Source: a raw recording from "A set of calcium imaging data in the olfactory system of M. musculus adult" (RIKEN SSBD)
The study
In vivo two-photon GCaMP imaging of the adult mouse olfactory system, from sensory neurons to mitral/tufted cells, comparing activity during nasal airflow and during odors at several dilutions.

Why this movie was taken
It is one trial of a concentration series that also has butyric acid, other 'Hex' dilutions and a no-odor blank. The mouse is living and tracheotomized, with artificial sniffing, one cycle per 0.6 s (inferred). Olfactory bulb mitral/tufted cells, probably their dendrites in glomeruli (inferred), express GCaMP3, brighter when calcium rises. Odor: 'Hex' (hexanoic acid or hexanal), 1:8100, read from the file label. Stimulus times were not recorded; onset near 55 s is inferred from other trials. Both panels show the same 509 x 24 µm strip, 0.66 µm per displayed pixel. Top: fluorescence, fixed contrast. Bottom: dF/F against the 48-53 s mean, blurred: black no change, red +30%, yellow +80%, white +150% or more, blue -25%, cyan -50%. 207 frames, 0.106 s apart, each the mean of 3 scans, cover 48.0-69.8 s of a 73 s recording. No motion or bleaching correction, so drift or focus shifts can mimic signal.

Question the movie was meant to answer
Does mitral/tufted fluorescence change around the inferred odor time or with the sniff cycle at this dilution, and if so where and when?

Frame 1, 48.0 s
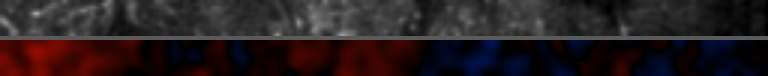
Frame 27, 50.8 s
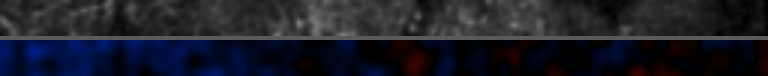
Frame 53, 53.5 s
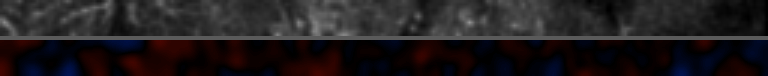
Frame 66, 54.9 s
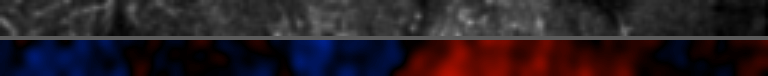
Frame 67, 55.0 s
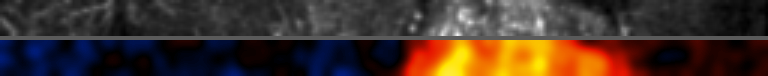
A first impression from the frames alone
Odor turns two opposing sniff rhythms into nearly matching ones. Seen: before odor the responding domain peaks about half a cycle from the end domain. From about 55.7 s it peaks within about 0.1 s of it, while the end domain hardly changes phase. Known: airflow alone can drive receptor axons, and sniff phase can carry odor information. Inference: airflow and odor may reach this glomerulus at different sniff phases, or the resting trough may reflect inhibition that odor drive overrides. A near reversal confined to one domain at a weak concentration could be a phase code.

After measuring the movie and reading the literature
Odor flips one territory's sniff rhythm by half-cycle
In one mouse, the patch of olfactory bulb that responds to the odor labelled Hex pulses out of step with its neighbours while only air is sniffed, but nearly in step with them during the odor, in all three Hex trials checked and not in the single blank.

What cannot be tested comes first: there is no airflow, valve or receptor-axon recording and no depth control, and everything comes from one territory in one mouse, with one trial per condition.

Sniffing clean air makes patches of the olfactory bulb glow rhythmically, and neighbouring patches need not peak together. The patch that responds to the Hex odor peaks about 141 deg away from the left end patch in air, and about 35 deg (60 ms) ahead of it during odor; the end patch moves only 21 deg. The change is a step at odor onset and involves nearly all pixels of the patch: 97% are antiphase to a neighbour before odor, none during it. The first reader's observation is confirmed.

It repeats in 3 of 3 Hex trials: 30 of 30 air cycles are antiphase to the neighbour and 0 of 24 odor cycles are. In the single blank, 18 of 18 cycles stay antiphase over the same two windows. The odor-driven part has nearly the same phase at all three dilutions (17-26 deg), so it is not specific to a weak concentration.

The proposed refutations do not hold. One toy indicator model moves phase by less than 10 deg; the end patch grows a large rhythm in butyric acid without flipping; sideways motion and clipping are negligible. Averaging three scans shifts all patches alike, and one scan is only 21 deg.

The biology is partly settled. Since the odor rhythm is about six times the resting one, a strong odor-locked drive replacing a weak rhythm suffices (inference). Whether the resting rhythm is airflow-driven excitation or inhibition by neighbours is open. The rhythm almost vanishes when the patch is depressed after odor in two Hex trials, but not in the third, where the patch is not depressed.

Three measurements complicate the picture. The patch does not return to antiphase after odor in any Hex trial within the clip. In the single butyric trial it starts in phase and goes antiphase. The blank's resting phase drifts by tens of degrees. Residual odor or a slightly different plane could contribute.

The main finding is not new. The dataset very probably belongs to Iwata, Kiyonari and Imai 2017, not opened; PMC12506969, which I opened in passages, summarises it as airflow oscillations of glomerulus-specific phase that odor shifts. PMC7378796 also reports mitral phase advance by odor. Only the opposite flips for two odors might be left as new, and they could not be checked against the source figures.

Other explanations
1) Slow GCaMP3 lag (about 3%). In one toy saturating model a 100-fold drive increase moves phase by at most about 9 deg; other indicator models were not tried. A pure delay would need about 205 deg (0.34 s). In butyric acid L grows from 5 to 42% and moves 40-50 deg earlier, no flip.
2) Motion, focus or clipping (about 5%). Sideways motion and clipping are excluded as causes; movement in depth cannot be tested.
3) Resting trough from lateral inhibition (about 50%, a sub-version of the best explanation). For: antiphase to neighbours; rhythm nearly gone when R lies 17-22% below baseline after odor in 2 of 3 Hex trials. Against or unexplained: in 1:100, R after odor is 11% above baseline with a strong odor-like rhythm. Untested.
4) Crosstalk from neighbours (about 7%). Light from in-phase neighbours cannot give antiphase; at the L-side border the phase jumps from about +44 to -99 deg within about 16 display pixels, with an amplitude dip to 1.1%.
5) Spontaneous drift of resting phase: real in the blank (tens of degrees over 20 s) but it gives no step.
6) Frame averaging or line timing: one raw scan is worth 21 deg at most, and all territories share it, so it cannot give a half-cycle change.

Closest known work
Nearest paper opened: PMC12506969 (passages read). It restates Iwata et al. 2017 (not opened, no PMC id found): airflow rhythm with glomerulus-specific phase, shifted by odor. Same phenomenon, probably the same data; PMC12506969 itself is a behavioural airflow study.
PMC7378796 (passages read): mitral and tufted cells have different resting sniff phases; excitatory odors advance putative mitral spikes (268.6 to 206.7 ms); mitral phase advance is thought to arise from greater inhibition at rest. Differs: single-cell spikes, much smaller shift.
PMC8059884 (passages read): glomerulus- and odorant-specific input latency; glutamate imaging, no resting-phase reversal in the passages read.
PMC13116878 (opened): only cites Iwata in the matched passages.
PMC2258318 (abstract only): mitral/tufted odor responses largely described as smooth sums of air and odor responses, close to the vector-replacement reading.
Left as new: at most the opposite flips for two odors in one territory, not checked against the source figures.

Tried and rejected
E as the reference end domain: rejected, its rhythm nearly vanishes during odor. Absolute butyric phases in a check: rejected, the fitted frequency (1.705 Hz) was pulled off by the odor step; refitted at 1.672 Hz. Indicator lag (one toy model), sideways motion, clipping, off-frequency noise and scan timing were tested and do not explain the step. Depth motion and receptor-axon input could not be tested. The last literature query was refused because the search limit was reached.

